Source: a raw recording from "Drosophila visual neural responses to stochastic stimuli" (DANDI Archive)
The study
The authors altered ion channel expression in single cell types of the fruit fly motion-detection circuit, to ask how the timing of excitatory and inhibitory inputs relates to the speed tuning of motion detection. Direction-selective T4 cells (light edges) receive excitation from Mi1 and Tm3 and inhibition from Mi4 and the amacrine cell CT1.

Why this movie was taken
It is one of many recordings made to measure activity in identified cell types during visual stimulation. This is a living female control fly with no manipulation listed (Mi1_GC6f); other flies in the set have altered channels in Mi1. Two-photon imaging (930 nm) of Mi1 neurons in the optic lobe; the single grey panel is GCaMP6f fluorescence, brighter when calcium rises. Four raw frames are averaged per movie frame, about 0.31 s apart, 0 to 59.69 s (taking the stated 13 Hz as correct), so faster changes are blurred. It is an excerpt (raw frames 949-1728 of 10105). The session used visual stimuli, but what was shown during this clip is not stored. Scale not recorded; orientation may be rotated or mirrored. Frames appear already motion-corrected, so black margins and jumps can occur; stripes or uniform flicker are probably stray stimulus light. Bleaching is not corrected. The clip was not chosen for its content and may be uneventful.

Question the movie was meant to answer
How does calcium in unmanipulated Mi1 neurons behave over time, and where, during a visual stimulation session?

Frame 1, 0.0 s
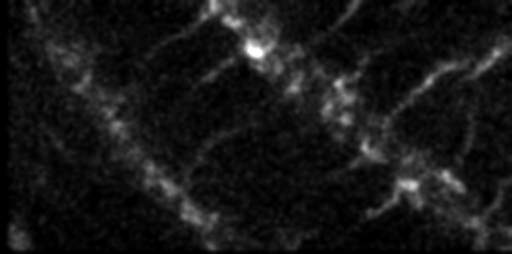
Mi1 neurons are columnar cells of the medulla, roughly one per visual column, each carrying the brightness signal from one point in the fly's view. In other work, Mi1 depolarises when light increases, largely because its lamina input L1, which releases inhibitory glutamate, falls silent; GABA receptors also help shape this ON response, so L1 is not the whole cause (PMC6845231). Mi1 receives input in layers M1 and M5 and signals in M9-M10, where it is probably cholinergic and excites T4 dendrites (PMC5435463). The study asks how the timing of such excitation relative to inhibition sets T4's speed tuning; this unmanipulated fly supplies the normal Mi1 calcium signal, read with GCaMP6f.

Here the arbors of neighbouring columns line up into two roughly parallel bands, joined by pieces of thin neurite that slip in and out of the optical plane. Neurites leave the brighter band on both sides, so it is probably M5 or M1, with the dimmer band perhaps a deeper layer, but the frame cannot settle this.

At this moment fluorescence is uneven: one varicosity in the brighter band far outshines its neighbours, while most terminals are moderate or faint. That column may hold high calcium, or its arbor may simply contain more indicator or lie better in focus. One frame gives only a starting level; changes over time must separate these.

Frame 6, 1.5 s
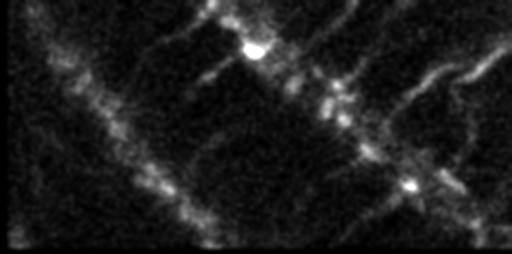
Many Mi1 columns appear to raise their calcium together. After sagging to a low near 0.6-0.9 s, GCaMP6f fluorescence climbs by 1.2 s and further by 1.5 s in varicosities along the brighter band, in the dimmer band and in some connecting neurites, while the dark space between them stays dark, which argues against stray stimulus light. Neighbouring columns view different points, so a shared rise would fit brightening over a wide part of the visual field, silencing L1 and releasing many Mi1 cells from inhibition at once; the stimulus here is unknown, so this is a guess.

Tissue movement is the main rival: several neurites change shape or fade between frames, so arbors are shifting through focus, and one cycle cannot exclude that.

The brightest varicosity outshines its neighbours through both dip and rise. This could mean more indicator, a higher resting level, or a calcium plateau longer than this interval. Its core sits at the ceiling of the display, which hides how much it changes, so 1.5 s cannot choose between these.

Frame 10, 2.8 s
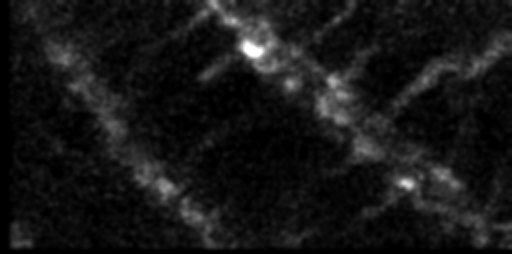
Mi1 calcium shows no clear new event here; GCaMP6f fluorescence in both bands drifts down from its 1.5 s level through 2.8 s, by roughly a quarter, and only isolated varicosities recover by then. Falling calcium after a shared response would fit, since GCaMP6f can decay within a few hundred milliseconds, but moving tissue explains much of it. As the arbors dim, they also lose sharpness: the thick neurite outside the brighter band looks smeared or doubled at 2.5 s, its thin neighbour fades from view, and another neurite between the bands shows at 1.8 s, then fades. Calcium alone would not redraw a neurite's course. This weakens the earlier reading of a shared rise, which may partly have been arbors coming into focus.

One varicosity farther along the brighter band dims, then regains brightness at 2.8 s while the elongated arbor beside it stays weak. This could be a column-specific response, but its attached neurite changes too, so refocusing is at least as likely. The brightest varicosity keeps its lead throughout.

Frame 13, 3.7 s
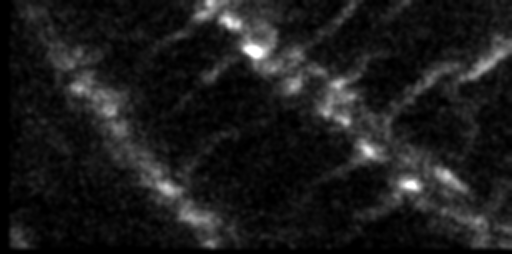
Many Mi1 columns probably raise their calcium together again. GCaMP6f fluorescence falls along both bands by 3.1 s, then climbs through 3.4 s to 3.7 s, while the space between them stays mostly dark. The low point is informative: at 3.1 s the neurites outside the brighter band look thin and crisp, yet most terminals are faint, so simple loss of focus explains that dip poorly. By 3.7 s the terminals are brighter although several neurites look broader. This second shared rise restores some support for the shared-response reading that I weakened at 2.8 s. Widespread release from L1 inhibition could produce it, but the stimulus is unknown and depth shifts can still mimic it.

Not every gain is calcium. At 3.4 s one varicosity in the brighter band sharpens into a junction with neurites on both sides, and a curved neurite appears between the bands, so part of its brightening is probably a change of plane. The elongated arbor that stayed weak at 2.8 s now brightens with its neighbours, which argues against a column-specific response there.

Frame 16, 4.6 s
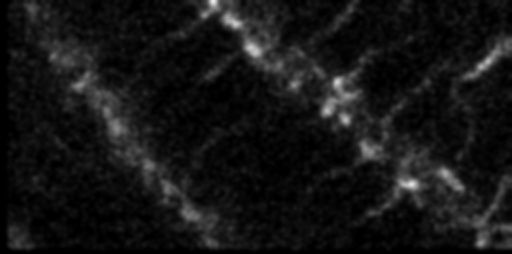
Calcium in many Mi1 columns probably subsides from the shared high at 3.7 s. GCaMP6f fluorescence falls stepwise along both bands through 4.6 s, while several neurites become thinner and crisper, so general defocus explains the loss poorly. A decline over most of a second is slow for GCaMP6f clearance alone, so Mi1 depolarisation may be fading gradually as L1 inhibition returns, though the stimulus is unknown.

The decline is uneven. The varicosity that led from the start falls furthest, losing over a third of its brightness until it barely exceeds its neighbours, and the haze of fine processes beside it dims in step. A fixed difference in indicator therefore cannot account for its lead: this column probably held high calcium until about 4 s, with focus as the rival. Farther along the same band, a cluster of varicosities stays fairly bright and resolves into separate swellings, probably one or more columns' branched arbor. Its persistence could mean local calcium or better focus. Focus is clearly shifting in places: a neurite and its junction emerge at the band's far end by 4.3 s.

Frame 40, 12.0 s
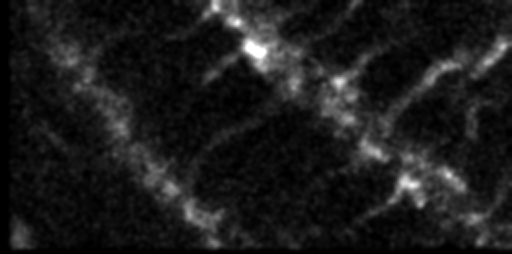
One Mi1 column probably raises its calcium and holds it high, while its neighbours change less. The varicosity that led at the start sinks to its neighbours' level by 7.1 s, jumps between 8.6 and 9.2 s, and stays far brighter through 12.0 s. The branched arbor farther along the band keeps nearly the same separate swellings at 4.6, 9.5 and 10.8 s, so local focus was similar and cannot easily explain the gain. A neurite joined to the varicosity and the fine processes beside it also brighten, as they would if calcium rose through one cell. Sustained depolarisation from brightening at that column's point in view is possible, but the stimulus is unknown.

The fall at 8.3 s is probably mostly motion, because neurites smear as terminals dim everywhere. Afterwards most of the dimmer band stays below its 7.1 s level while the brighter band recovers, but one dimmer-band terminal, on the side toward which the leading column's neurite points, brightens by over half along with it. It is probably the same column's arbor in the second layer, which would mean that calcium rises across the cell's layers while other columns stay quiet. A tilted plane remains possible, since a neurite outside the brighter band thickens and a curved one appears between the bands.

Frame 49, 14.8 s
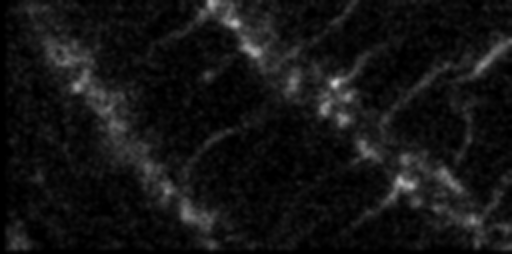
The Mi1 column that held high calcium probably comes down from its plateau. Its varicosity stays far brighter than its neighbours through 13.8 s, fades by 14.2 s and loses its lead by 14.8 s, and the joined neurite dims with it. The branched arbor farther along the band keeps its separate swellings and dims much less, so a fall in this column's depolarisation is plausible; the loss, over about a second, is slower than GCaMP6f clearance alone usually needs. Focus also contributes: by 14.8 s the halo of fine processes beside the varicosity has faded and its neurite has shrunk to an isolated spot.

Just before this fall, other columns rise briefly. At 13.5 s varicosities, outer neurites and the dimmer band brighten together, each band by over a quarter, then decline. The dimmer band follows almost as strongly as the brighter one, so this looks like a short event shared across columns and layers rather than a tilt that favours one band. A shared calcium rise would fit, but since neurites brighten too, a brief movement through focus could produce it.

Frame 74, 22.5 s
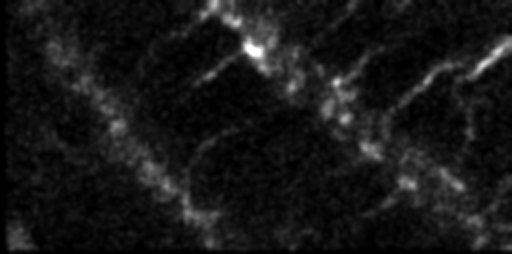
The Mi1 column that led earlier raises its signal again after several seconds near its neighbours' level, probably through calcium. Its varicosity stays modest from 14.8 to 19.4 s, nearly doubles in one step by 19.7 s, and from 20.6 s holds a plateau through 22.5 s, with its joined neurite brightening too. That neurite was visible at 16.0 s while the varicosity stayed dim, so loss of the cell from focus does not fully explain the low period, and the return shows that the earlier fall was not bleaching. This onset comes about 11 s after the last one, which would fit a repeating increase in light at that column's point in view, but the stimulus is unknown.

Before the rise, two brief changes affect many columns. At 16.6 s both bands and several neurites brighten for a single sample, then drop back, and by 19.1-19.4 s almost everything is faint. Both could be movement as easily as calcium.

Focus remains a rival for the main rise as well: the halo returns, outer neurites brighten and most of the dimmer band weakens, much as when this column led before. The branched arbor dims by 18.5 s and recovers by 22.5 s, consistent with a weaker shared calcium rise or the same refocusing.

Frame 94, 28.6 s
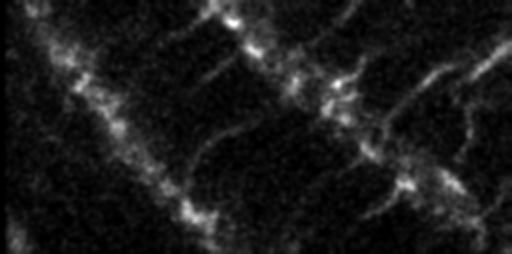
Many Mi1 columns probably raise their calcium together twice in this interval. The first rise is brief: at 23.7-24.0 s GCaMP6f fluorescence jumps by about half in both bands, and outer neurites brighten with it, so a short movement through focus may contribute. The leading column then ends its episode, its varicosity falling by half to its neighbours' level between 23.7 and 24.6 s while the branched arbor keeps crisp, bright swellings. Its own calcium therefore probably dropped. The same order, a brief shared rise and then the leader's fall, occurred at 13.5-14.8 s.

The second rise builds unevenly to 28.3-28.6 s, with a setback at 28.0 s. The usually dimmer band ends well above its 22.5 s level. The branched arbor and the curved neurite look much as they did at 22.5 s, and the thick outer neurite is no brighter, so refocusing or a general gain explains this rise less well. Wide release from L1 inhibition would fit, but the stimulus is unknown. The leading varicosity only begins to recover by 28.6 s, when the adjacent varicosity is at least as bright.

The dimming around 25.5 s is mostly uninformative about Mi1 activity, because terminals and neurites blur together as tissue shifts.

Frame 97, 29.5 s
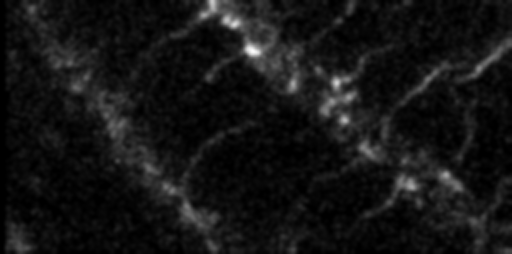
Calcium in many Mi1 columns probably falls back from a shared high. The high itself peaks at 28.9 s, when the brighter band, including the branched and elongated arbors, gains GCaMP6f fluorescence while the dimmer band holds its level. Dimmer-band terminals then weaken by 29.2 s and are much fainter by 29.5 s, when most brighter-band terminals have lost about a third as well. The curved neurite reaching the dimmer band stays visible and becomes crisper, so simple blur does not explain the loss. A fall over about 0.6 s is compatible with GCaMP6f clearance once Mi1 depolarisation ends, perhaps as L1 inhibition returns, but the stimulus is unknown.

The leading column shares the rise at 28.9 s but loses less, so its varicosity still outshines its neighbours at 29.5 s; it has probably begun another episode. The varicosity next to it also keeps much of its signal. The ring-like halo of fine processes is present again, and neurites between the bands lengthen, so a change of plane contributes. The unequal loss between bands is weak evidence for layer-specific calcium.

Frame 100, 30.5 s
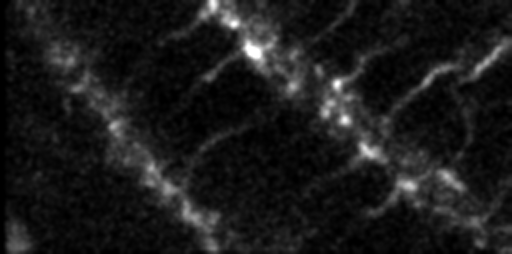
The leading Mi1 column probably keeps raising its calcium, and many neighbours share part of the gain. Its varicosity gains GCaMP6f fluorescence in two steps, by 29.8 s and again by 30.5 s. At 29.8 s other brighter-band varicosities and the dimmer band rise a little too, but the branched arbor farther along gains little through 30.2 s while looking softer, so sharper focus across the field does not explain the leader's early gain. Its joined neurite also looks straighter and more continuous by 30.5 s, so a local change of plane may add to it.

The later, wider rise is harder to read. Between 30.2 and 30.5 s the branched arbor brightens, but its swellings also separate into sharp points, so refocusing probably contributes much of that step. The dimmer band recovers above its 29.5 s level while the leading column stays high, so the two do not always trade places, as a simple tilt of the plane would require. A shared release from L1 inhibition on top of one column's stronger response is possible, but the stimulus is unknown.

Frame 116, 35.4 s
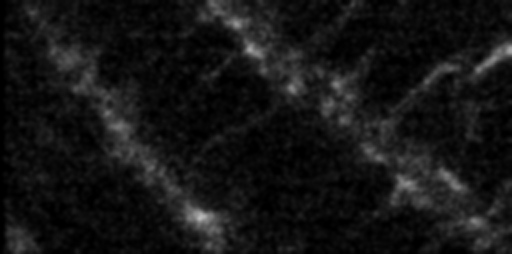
The leading Mi1 column probably holds high calcium for several seconds, then loses it quickly. Its varicosity stays far brighter than its neighbours through 34.2 s, but by 34.5 s it barely exceeds them. Focus explains this poorly: the curved neurite remains visible, and terminals farther along the band stay crisp and fairly bright. The halo of fine processes keeps its ring shape but loses about the same fraction of brightness as the varicosity, as expected if both belong to one arbor whose calcium falls. A loss within a few tenths of a second is compatible with GCaMP6f clearance after Mi1 depolarisation ends, perhaps as L1 inhibition returns, though the stimulus is unknown.

Many other columns brighten at 33.8 s, including in the dimmer band, which had sagged by 32.0 s. A shared calcium rise is possible, but neurites brighten and sharpen too, so refocusing may contribute. As at 13.5 and 23.7 s, about 10 s apart, this brief shared rise comes just before the leading column falls, so the two may mark the same change in the stimulus.

By 35.4 s, the branched arbor and several neurites blur and fade while one dimmer-band terminal brightens, so tissue movement probably explains much of this last change.

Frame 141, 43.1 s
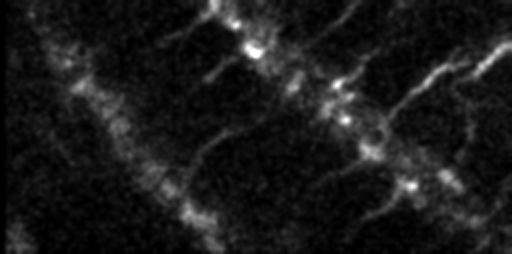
The leading Mi1 column probably raises its calcium again first, and its neighbours join later. Its varicosity stays low at 36.6 s, although thin neurites are crisp there, and nearly disappears in the field-wide dimming at 37.8 s. By 39.4 s it is far brighter than the rest, and it keeps that lead at 40.6 s even as arbors and neurites smear, so sharper focus does not explain it well. Repeated release from L1 inhibition at one point in view could do this, but the stimulus is unknown.

From 41.8 to 43.1 s the branched arbor, its joined neurite and other brighter-band varicosities brighten strongly. The curved neurite is about as visible at 36.6 s as at 43.1 s, which supports a real shared calcium rise, but swellings also sharpen and outer neurites thicken, so refocusing probably adds to it.

The dimmer band regains only about its 36.6 s level, so the rise is uneven between bands; a tilted plane or different sampled columns remain likelier than a layer difference.

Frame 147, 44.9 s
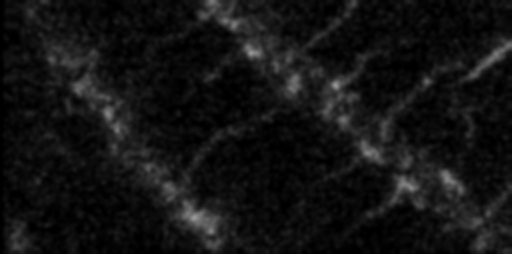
Calcium in many Mi1 columns probably peaks together and then subsides, with the leading column falling first and furthest. The dip at 43.4 s says little about activity, because arbors and neurites smear. At 43.7 s both bands reach one of their highest levels so far, each about a quarter above 43.1 s, so the shared rise is less uneven than I described then. As at 13.5, 23.7 and 33.8 s, this brief shared peak comes just before the leader drops, at a spacing of about 10 s. Its varicosity loses most of its GCaMP6f excess by 44.3 s, while the branched arbor keeps separate swellings and fades more gradually through 44.9 s. General defocus explains that order poorly. A fall over about 0.6 s is compatible with GCaMP6f clearance after Mi1 depolarisation ends, perhaps as L1 inhibition returns, but the stimulus is unknown.

The dimmer band then declines somewhat less than the brighter one, but still ends below its 43.1 s level. Focus is shifting: neurites brighten with the arbors at 43.7 s, and by 44.9 s the curved neurite is traceable farther toward the brighter band, while an outer neurite fades in patches. Part of the peak and of the last dimming may therefore be a change of plane.

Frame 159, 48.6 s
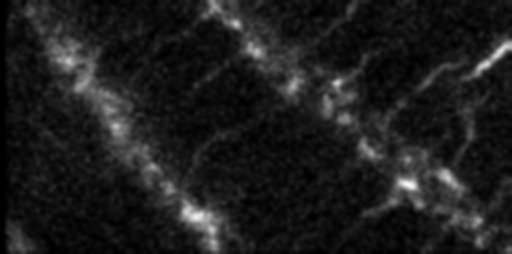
Many Mi1 columns probably raise their calcium together at the end of a quiet few seconds, this time most strongly in the dimmer band. GCaMP6f fluorescence stays low through 46.2 s. Dimmer-band terminals brighten at 46.8 s while most of the brighter band changes little, but this fades by 47.4 s, so it is at most a brief, weak response. By 48.6 s terminals along the dimmer band are well above their 44.9 s level, yet the curved neurite reaching them is no brighter, which favours calcium over refocusing there. Wide release from L1 inhibition could drive this, but the stimulus is unknown.

The brighter band is less clear. What is probably the leading varicosity gains again, but swellings sharpen and outer neurites brighten too. Arbors had smeared at 48.0 s, so part of the last step is recovery of focus. With the dimmer band now showing the wider gain, a fixed difference between layers looks still less likely.

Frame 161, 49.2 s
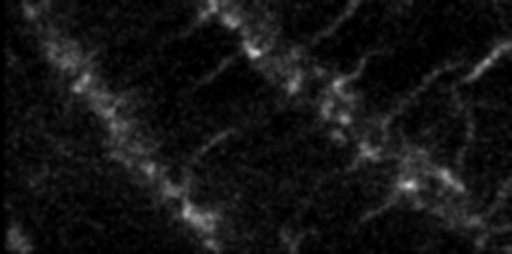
Calcium in many Mi1 columns probably falls back from the shared high, slightly more in the dimmer band. Its terminals keep their GCaMP6f fluorescence through 48.9 s, then drop by about a third along nearly the whole band by 49.2 s, much as they did at 28.9-29.5 s. A fall within about 0.3 s is fast but compatible with GCaMP6f clearance if Mi1 depolarisation has ended, perhaps as L1 inhibition returns; the stimulus is unknown.

The brighter band falls almost as much, by about a quarter. The leading varicosity, which had brightened briefly by 48.9 s, dims again, as do the elongated arbor and the brightest varicosity farther along, although the latter still stands out and the branched arbor keeps separate swellings. Because structures stay resolved while they dim, blur alone does not account for the loss. The leader's brief gain ends with everyone else's, so it is part of the shared event rather than one of its long episodes.

A change of plane still contributes. The curved neurite sharpens at 48.9 s but is cut short by 49.2 s, the thick outer neurite dims, and other neurite pieces emerge. The size of the calcium fall is therefore uncertain.

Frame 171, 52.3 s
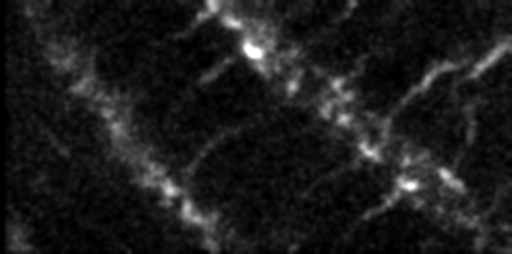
The leading Mi1 column of earlier episodes probably raises its calcium again, and others join it by 52.3 s. Its varicosity, on the far side of the branched arbor from the elongated arbor, gains GCaMP6f fluorescence by 50.8 s and stays bright through 51.7 s, with its halo and joined neurite brightening alongside. The branched arbor remains soft and moderate meanwhile, so general sharpening does not explain the lead. The onset comes about 11 s after the one at 39.4 s, close to the spacing of earlier episodes. Repeated brightening at this column's point in view could produce it, but the stimulus is unknown.

The wider step between 51.7 and 52.3 s is less certain. The branched arbor, elongated arbor and nearby varicosities brighten together, yet swellings also sharpen and outer neurites brighten, so refocusing probably adds to any shared calcium rise. The dimmer band recovers from its low at 50.2 s only unevenly, but the terminal that brightened with the leader at 9-12 s gains again by 52.3 s.

Both bands fade through 49.8-50.2 s while depth is shifting, so this dip is weak evidence of falling calcium. The curved neurite reaches the brighter band by 51.4 s, then changes course by 52.3 s, confirming that movement.

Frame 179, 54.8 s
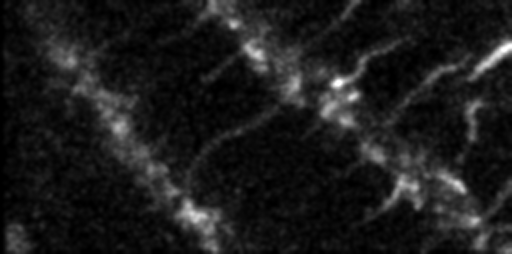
The leading Mi1 column probably loses calcium again, while another column along the same band gains it. The leading varicosity stays bright through 53.8 s but has lost its lead by 54.5 s, and regains only a little by 54.8 s. The branched arbor is crisp at 54.5 s, so general blur does not explain the loss. Fading depolarisation as L1 inhibition returns could do so, but the stimulus is unknown.

Before this, many columns share a probable rise: from 53.2 to 53.8 s, GCaMP6f fluorescence climbs in both bands, while the curved neurite, already traceable at 53.2 s, changes less. Outer neurites also brighten, so focus may add to it. A brief shared rise just before the leader's fall also came at 43.7 s, about 10 s earlier, so both may be locked to one repeating event.

The branched arbor's gain at 54.8 s is less certain. One swelling and its attached neurite brighten together, as expected if calcium rose through one cell, but that neurite became more continuous by 53.5 s and longer by 54.8 s. The dimmer band and the thick outer neurite brighten too, so a change of plane or a wider event contributes.

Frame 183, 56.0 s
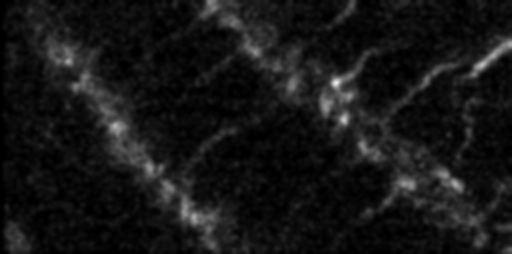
Calcium in many brighter-band Mi1 columns probably eases down from its 54.8 s level, but moving tissue makes the size of the fall uncertain. The drop at 55.1 s says little about activity, because terminals soften and outer neurites broaden together. By 55.7 s neurites are crisp again, yet most brighter-band varicosities stay below their 54.8 s GCaMP6f level, and they remain so at 56.0 s; blur alone therefore explains the loss poorly. Fading depolarisation as L1 inhibition returns would fit, though the stimulus is unknown.

The cluster that gained at 54.8 s dims at 55.1 s, recovers its brightest swelling by 55.7 s, then weakens again, so its gain did not develop into a sustained response. The dimmer band changes little overall, apart from weakening in its brightest terminal.

Depth clearly shifts: a short outer neurite loses its thick, hooked form and reappears thinner, while a faint process emerges beside the thick neurite's tip.

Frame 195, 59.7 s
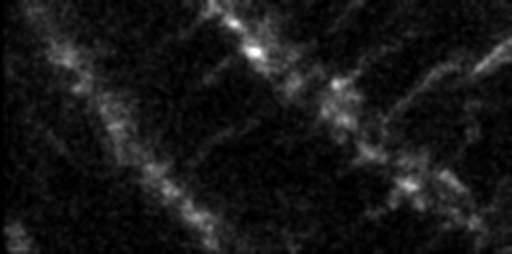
The leading Mi1 column of earlier episodes probably raises its calcium sharply as the clip ends. Its varicosity stays modest through 59.1 s, nearly doubles by 59.4 s and holds that level at 59.7 s, far outshining most neighbours. Its halo and the next varicosity along brighten too. At 59.7 s the branched arbor's swellings merge and outer neurites soften, so general sharpening does not explain the lead, though a local plane change could contribute. The onset comes about 9 s after the one at 50.8 s, in keeping with the spacing of earlier episodes, so a repeating increase in light at that point in view is a reasonable guess. Two samples cannot show how long it lasts.

Before this, the dimmer band brightens at 56.6 s and then weakens. Blur confounds the drop at 57.2 s, but its terminals remain fainter at 57.8 s although the curved neurite and branched arbor are crisp, favouring a brief calcium rise. Both bands are low at 59.1 s despite traceable neurites, so the late jump starts from low calcium in many columns.

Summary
Mi1 neurons carry the brightness signal of individual visual columns to T4. In other work, light silences L1, which helps release Mi1 from inhibition so that it depolarises and excites T4, probably with acetylcholine; GABA receptors contribute too (PMC6845231, PMC5435463). Here GCaMP6f reports calcium in two bands of Mi1 arbors, probably different medulla layers.

One column dominates and repeats. Its varicosity is bright from 0 to about 4 s, then again at about 9-14, 20-24, 29-34, 39-44 and 51-54 s, and rises once more at 59.4 s. Each episode lasts roughly 4-5 s at about twice the quiet level, an underestimate because its core reaches the display ceiling. Its halo, its joined neurite and one terminal in the dimmer band follow it. Some brighter-band arbors and an outer neurite follow more weakly, whereas much of the dimmer band is slightly lower during the episodes. Brief rises shared by both bands come near 3.7, 13.5, 23.7, 33.8, 43.7 and 53.8 s, each just before the leader falls; others, as at 28.9 and 48.6-48.9 s, do not fit that place in the cycle. Shifting tissue repeatedly blurs or redraws neurites, so many smaller changes remain ambiguous.

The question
This movie answers much of it. Calcium in one unmanipulated Mi1 column probably alternates between high and low on a regular 10 s cycle, while most other imaged columns show weaker cycling or irregular shared changes. A 10.1 s cycle accounts for about 79% of the leading varicosity's variation, against about 5% for a typical other period. Focus does not explain it well: neurites and far arbors look similar in the high and low phases, overall sharpness is nearly the same, and when the arbors away from the leader match most closely, its signal still differs about 1.8-fold. Two other unmanipulated flies in the set show the same 10 s cycle, nearly in step across both bands.

The movie cannot show what drives the changes, because stimulus timing is missing. Nor can it establish layer differences, response size or fast kinetics, given moving tissue, the clipped signal and 0.31 s averaging.

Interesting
The shared 10 s period across three flies points to a repeating stimulus rather than a rhythm private to one column. Alternating light and dark of about 5 s each would fit the half-cycle length, and 5 s full-field flashes evoke a peak and a lasting plateau in Mi1 elsewhere (PMC6845231). Confidence in stimulus locking is moderate to high, in the kind of stimulus low. Test: align the full recording to the stimulus log.

One dimmer-band terminal follows the leader (correlation about 0.8) while most of that band does not. It is probably the same Mi1 cell in another layer, so the bands' independence elsewhere may reflect different columns rather than layer-specific calcium. Confidence is moderate. Test: image single, sparsely labelled Mi1 cells across layers with a calcium-insensitive second fluorophore.

In this fly few columns cycle strongly, whereas in the other two most do. The imaged columns may mostly view points off the stimulus display, or respond weakly. Confidence is low. Test: map each column's receptive field, then compare responses to identical flashes centred on each.

The brief shared rises before each fall could be a response to the stimulus change or a small movement locked to it, because neurites brighten too. Confidence is low. Test: repeat with the second fluorophore to separate calcium from motion.

